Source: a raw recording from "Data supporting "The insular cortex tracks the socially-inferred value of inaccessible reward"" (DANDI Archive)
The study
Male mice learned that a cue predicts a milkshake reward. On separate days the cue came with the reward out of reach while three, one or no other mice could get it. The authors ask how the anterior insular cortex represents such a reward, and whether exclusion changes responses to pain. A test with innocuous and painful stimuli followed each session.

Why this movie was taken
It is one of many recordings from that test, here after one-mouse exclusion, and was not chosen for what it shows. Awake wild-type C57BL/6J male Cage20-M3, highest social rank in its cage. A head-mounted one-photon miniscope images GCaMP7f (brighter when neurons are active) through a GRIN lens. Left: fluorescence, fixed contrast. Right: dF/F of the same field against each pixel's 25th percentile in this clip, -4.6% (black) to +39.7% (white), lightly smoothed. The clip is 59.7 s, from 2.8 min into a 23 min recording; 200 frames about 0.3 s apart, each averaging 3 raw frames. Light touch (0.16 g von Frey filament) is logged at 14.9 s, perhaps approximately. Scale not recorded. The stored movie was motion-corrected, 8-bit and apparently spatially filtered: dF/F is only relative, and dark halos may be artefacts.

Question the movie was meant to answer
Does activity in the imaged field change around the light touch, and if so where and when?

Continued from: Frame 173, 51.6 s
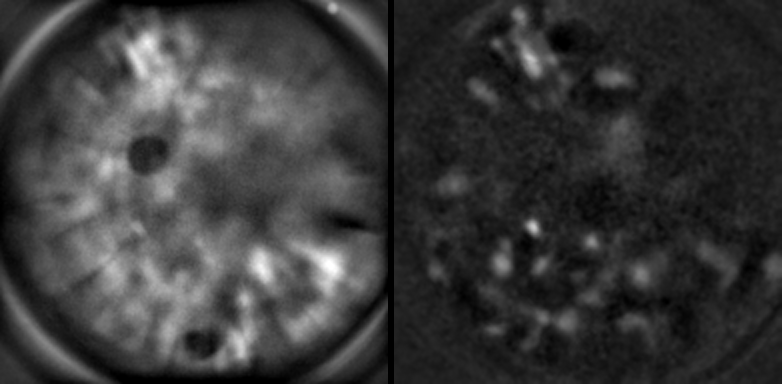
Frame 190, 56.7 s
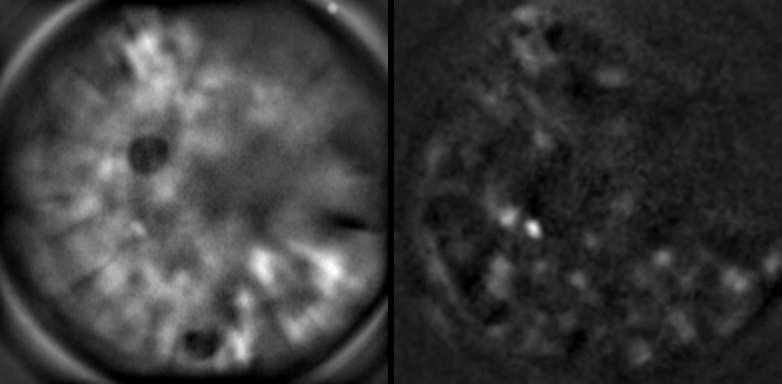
The insular population quiets in its formerly leading group while activity builds around the tiny source, 37–42 s after the logged touch. The cells near the first dark disc's closest margin dim steadily over about 5 s, as does the central glow, consistent with slowing firing and calcium clearance.

The tiny source is near the display ceiling by 52.5 s and stays bright in the same place. Beside it, a diffuse patch appears around 54.0–54.9 s, then condenses into a compact spot by 55.8 s that strengthens by 56.7 s. Probably one neighbouring cell begins firing repeatedly and stands out from neuropil or out-of-focus signal; shared local input is possible. In the opposite sector, two separate spots emerge by 54.9–55.8 s, continuing the turnover.

A faint spot growing from about 53.4 s overlies the first disc's edge, so displacement or scattered light is likelier than firing. A curved bright line surrounds a newly darkened side-margin area; the lens rim hardly moves on average, so a filtering halo or small focus change is likelier than a sideways shift or inhibition.

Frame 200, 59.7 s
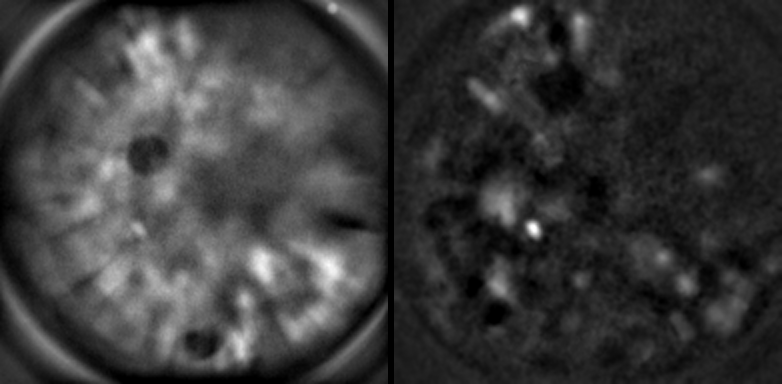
The insular population fires a fresh burst and then recruits several more groups 42–45 s after the logged touch, still ordinary turnover. An elongated source between the first dark disc and the lens margin is absent at 56.7 s, bright by 57.3 s, peaks near 57.6 s and loses about half its signal in 2 s, with raw fluorescence following. It matches the flank spot that peaked at 47.4 s and rose weakly at the logged touch, so the same cell or cluster is firing again. The lower-sector streak also returns near 56.7–57 s, its fifth rise, about 13.5 s after the previous one.

The tiny source stays bright while a broad patch spreads beside its compact neighbour from 58.8 s, probably neuropil or out-of-focus cells joining. By 59.7 s two margin sources also brighten; the lens rim barely moves, so the dark areas around them are more likely halos or quiet cells than shift. The faint streak over the disc remains doubtful as firing.

Across the clip, the source that rose at 15.0–15.6 s remains the best touch candidate because it stays near baseline at all other times. Comparable bursts elsewhere occur throughout, so repeated touches would be needed to tell a response from background.

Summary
Insular neurons integrate taste, reward value and body signals. When they spike, calcium enters and GCaMP7f brightens quickly. The sources here typically take 2–5 s to lose half their signal, slower than the indicator alone should need (about 0.3 s in fly visual neurons; PMC10060165), so most fades probably show firing tapering off. In this awake mouse, activity was sparse and passed between changing groups throughout. New onsets were densest near 13 s. A band between the first dark disc and its nearest lens margin rose from 13.2 s and peaked near 14.7–15.0 s. A compact source beside the disc switched on at 15.0–15.6 s. Clearly active tissue then shrank from about 7% of the lens field at 13.8 s to 3% by 18.6 s and 2% by 24–30 s. Separated groups rose together near 30 s, and activity was most widespread (about 8%) near 40–42 s. The group nearest the lens margin led from 36 to 46 s and dimmed by 56.7 s. Dark ovals often proved to be quiet cells that later fired, deepened by filtering halos. The lens rim moved too little for sideways shift to explain the main sources.

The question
The movie answers partly. Activity does change around the logged touch (14.9 s), but as local turnover, not a field-wide surge. The best candidate is the compact source between the first dark disc and the side margin: absent at 14.7 s, strong by 15.6 s, down to a third of its peak at 20.4 s, and near baseline otherwise. The lower side-margin group and a streak at the second disc's edge began in the same 0.3 s; a flank source began at 14.7 s. However, about 12 sources switched on around the log, against 16 in the two seconds before and a clip maximum of 20. The flank source fired more strongly at 47.4 and 57.6 s without a logged touch. In this mouse's hot-water clip after tone-only control, the same count reached that clip's maximum at the stimulus, although pinprick and pressure in other mice gave no clear peak. With one trial and an approximate log, touch cannot be separated from arousal, movement or background firing.

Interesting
1. The tiny source brightened in two long episodes at one position, from about 22 to 40 s and from 50 s to the end. Its position stayed fixed and it did not broaden as it dimmed, so a neuron is likelier than a particle moving through focus. Confidence is moderate. Full-rate traces and a calcium-independent channel would test this.

2. One lower-sector streak rose five times with the same shape, near 10, 16, 30, 43 and 57 s, the last four about 13.5 s apart. It could be a cell with slow rhythmic input, or chance. Confidence is high that the source recurs, low for a rhythm. The whole 23 min recording would test it.

3. Neighbouring sources near the lens margin reached half their rise in turn (36.3, 37.2, 37.5, 39.6, 40.8 and 45.6 s). This could be local sequential recruitment. Confidence is low to moderate. Source extraction and lag analysis against time-shuffled traces would help.

4. The margin band rose 1–2 s before the logged touch. It could reflect anticipation of the filament, movement or a late log. Confidence is low. Video-timed contact, sham approaches and repeated trials could distinguish these.

